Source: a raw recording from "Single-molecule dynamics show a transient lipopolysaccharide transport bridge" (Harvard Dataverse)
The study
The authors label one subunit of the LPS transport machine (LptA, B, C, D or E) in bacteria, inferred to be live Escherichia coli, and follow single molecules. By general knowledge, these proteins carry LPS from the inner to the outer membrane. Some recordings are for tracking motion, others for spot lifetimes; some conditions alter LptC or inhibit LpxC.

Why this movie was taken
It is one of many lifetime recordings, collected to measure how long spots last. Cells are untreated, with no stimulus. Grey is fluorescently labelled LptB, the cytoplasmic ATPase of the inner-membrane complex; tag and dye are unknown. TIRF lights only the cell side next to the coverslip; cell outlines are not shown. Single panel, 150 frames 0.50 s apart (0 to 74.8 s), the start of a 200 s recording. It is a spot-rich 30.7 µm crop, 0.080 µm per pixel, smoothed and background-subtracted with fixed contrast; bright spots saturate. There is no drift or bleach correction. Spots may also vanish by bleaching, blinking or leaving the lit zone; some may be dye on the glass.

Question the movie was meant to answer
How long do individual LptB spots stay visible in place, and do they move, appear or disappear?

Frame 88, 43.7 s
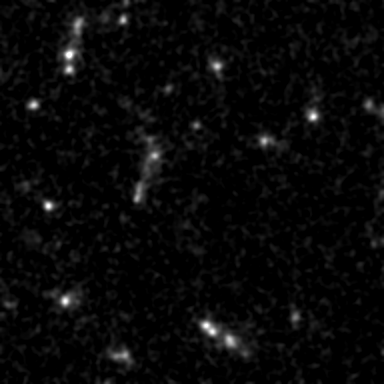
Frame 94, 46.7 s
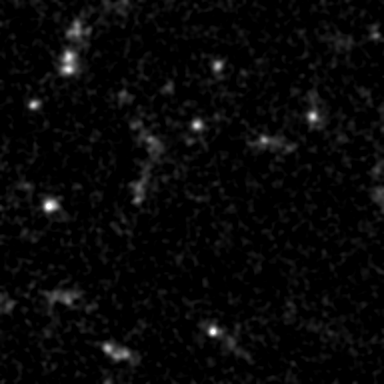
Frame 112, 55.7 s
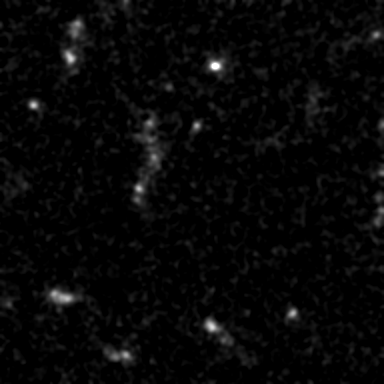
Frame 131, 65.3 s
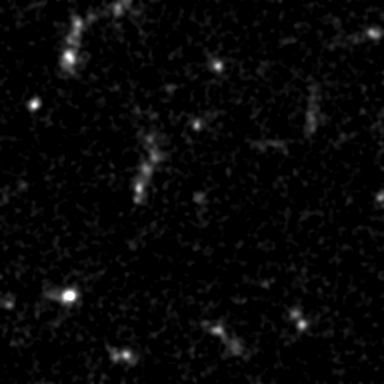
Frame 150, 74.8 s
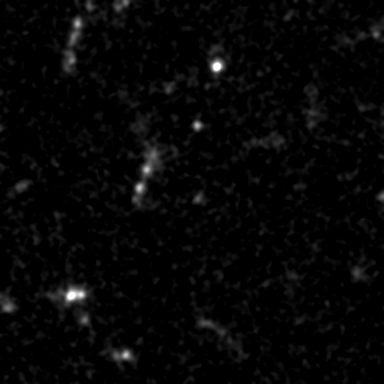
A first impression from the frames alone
An LptB site in one cell is occupied for about 30 s, longer than any single within-cell hold in the summary, and was used earlier. Seen: two LptB spots resolve at 44.7 s. The notes follow one only to 53.2 s. The inner site carries signal in essentially every sheet frame from 44.7 to 74.8 s, brightening at 61.7-65.3 s, with its position steady to about 0.2 µm by eye. Cell-like haze lies beside it, so glass-bound dye is less likely. Signal condensed near the same place at 10.0 s and 20.1-25.6 s, when the cell otherwise showed only a streak. Known: outer-membrane partners barely diffuse, so a bridge could mark a fixed place. Inference: one very long-lived complex, or a persistent dock that reloads with LptB. The brightness changes favour at least two molecules, or blinking.

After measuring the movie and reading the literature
One LptB spot stays put over 34 seconds
In one bacterium, a single spot of the LPS-export motor protein LptB stayed at one place for at least 34 seconds; nothing shows that the place is a reusable dock, and holds of this length also occur elsewhere in these recordings, including at places that look like bare glass.

LptB belongs to the inner-membrane complex that pulls LPS out of the membrane. When that complex diffuses, a half-second frame smears it into a streak; when it is anchored, it shows as a sharp spot. The question was whether one spot held unusually long and whether its place is a dock used repeatedly.

What counts against the report comes first. Neither of the two earlier 'uses' (0 of 2) lies within site A's scatter of about 0.05 um: one is 0.39 um off, the other a brief flicker about 0.25-0.3 um off. A random spot on this short cell would come within 0.39 um 21-30% of the time. The brightening at 62-65 s is another spot, resolved beside A. A is not the longest hold in its cell: dimmer spot B lasts about 43 s. Nor is it rare: 23 of 246 strictly filtered tracks in haze-positive places of four LptB movies reach 34 s, and so do 11 of 144 at glass-like places. Survival to 34 s is 0.143 and 0.122, so duration alone cannot identify a bridge.

What holds: in 1 cell, A is occupied in 68 of 68 frames from 41 s to the end of the file, at least 34 s, without a gap and without an intensity step (p 0.39). Of the four well-sampled holds there, two last at least 34 s, both cut off. Background frames are almost uncorrelated in time (0.076), so averaging did not make it; spatial smoothing can merge objects closer than about 0.3 um; the 75 s excerpt hides the end.

I think one labelled LptB complex sat still inside this cell, about 65%. The main reason is sparsity: bare glass would give 0.064 such landings per cell-sized area, against three holds here. Label stuck beneath the cell, at perhaps 18%, remains possible, since debris may be denser there. An apparent capture at the onset is not supported: whole-cell signal runs 3.41, 2.25, 2.97 units across it. The end of spot C does not separate release from bleaching either. That the anchor is a bridge is untested; it needs a second colour and the dye's bleaching time.

The source paper could not be opened, so whether it plots such holds is unverified; from memory it reports 5-10 s bridges and two decay classes. The nearest paper opened says that work found LPS extends bridge lifetime. Another says docking points do not appear limited, and TolA shows that outer-membrane coupling can immobilise an inner-membrane protein. New here is only one measured long hold.

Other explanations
1. Persistent dock reloaded with LptB (about 5%). For: signal at 10 s, 20-27 s and 61-64 s in the same part of the cell. Against: 0 of 2 earlier events and 0 of 1 visitor lie within A's scatter; no gap at A; a random spot on this short cell falls within 4.8 px of a site 21-30% of the time. Swaps faster than 0.5 s cannot be seen.
2. Dye or LptB on glass under the cell (about 18%). For: glass-like sites gain fixed spots mid-movie with the same survival, up to 60 s; similar jitter; capture not supported by signal conservation; A-B jitter correlation of 0.37 and 0.22 does not prove common motion (overlapping fits), and A also correlates with a distant fixed spot at 0.36 in x. Against: 0.064 expected landings per cell area; labelled debris may however be denser beneath cells, which the bare-glass rate does not measure.
3. Two or more LptB at A, constant in number (about 10%; one LptB dimer could carry two dyes). Against: brightness about that of isolated spots and no step.
4. Blinking as the cause of the 62-65 s change: rejected, displaced second spot resolved.
5. Drift, focus, splice, averaging or display artefact: under 2%.

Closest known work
Nearest that I opened: PMC12498426, which says that the source work found LPS stabilises the Lpt bridge and extends its lifetime. Same: bridge lifetimes vary. Differs: in vitro NMR, no spot data. Left as new: one measured hold of at least 34 s in one cell, nothing about mechanism.
PMC11898776 (opened): LptD is present also where LPS is not inserted and docking points 'do not appear to be limited', which gives no support to a special dock; bulk imaging.
PMC5852019 (opened): single GFP-TolA, normally mobile, becomes restricted like outer-membrane proteins when ColE9 couples it across the envelope. Same principle, different protein, no site reuse.
PMC10842706 (source; tried, unreadable): same data.
PMC12738788 (opened): LptB2FGC structures, no dwell times in the passages read. PMC13742822 (opened, short text): LptB2FGC-LptH structure, no match for lifetimes. PMC8727689: seen in search only.

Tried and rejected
Reload at A: no gap, no step. Blinking at 62-65 s: a displaced second spot. Earlier use of the same site: 0.39 um and about 0.25-0.3 um off, chance 21-30% at 4.8 px. Uniqueness: 23 of 246 strict LptB tracks reach 34 s, and B beside A is longer. Withdrawn from my first draft: 'onset looks like capture' and 'C is released rather than bleached', because the whole-cell signal is not conserved at either event. Jitter correlation as an in-cell test: undecided. Haze as a cell/glass classifier: imperfect, since crowded glass can read as cell; the strict filter left 12 main-movie tracks undetermined. Tracks shorter than 6 frames were not counted, so the survival figures apply only to spots already visible for about 3 s. One movie (other3) has larger position scatter, up to 2.7 px, suggesting drift.

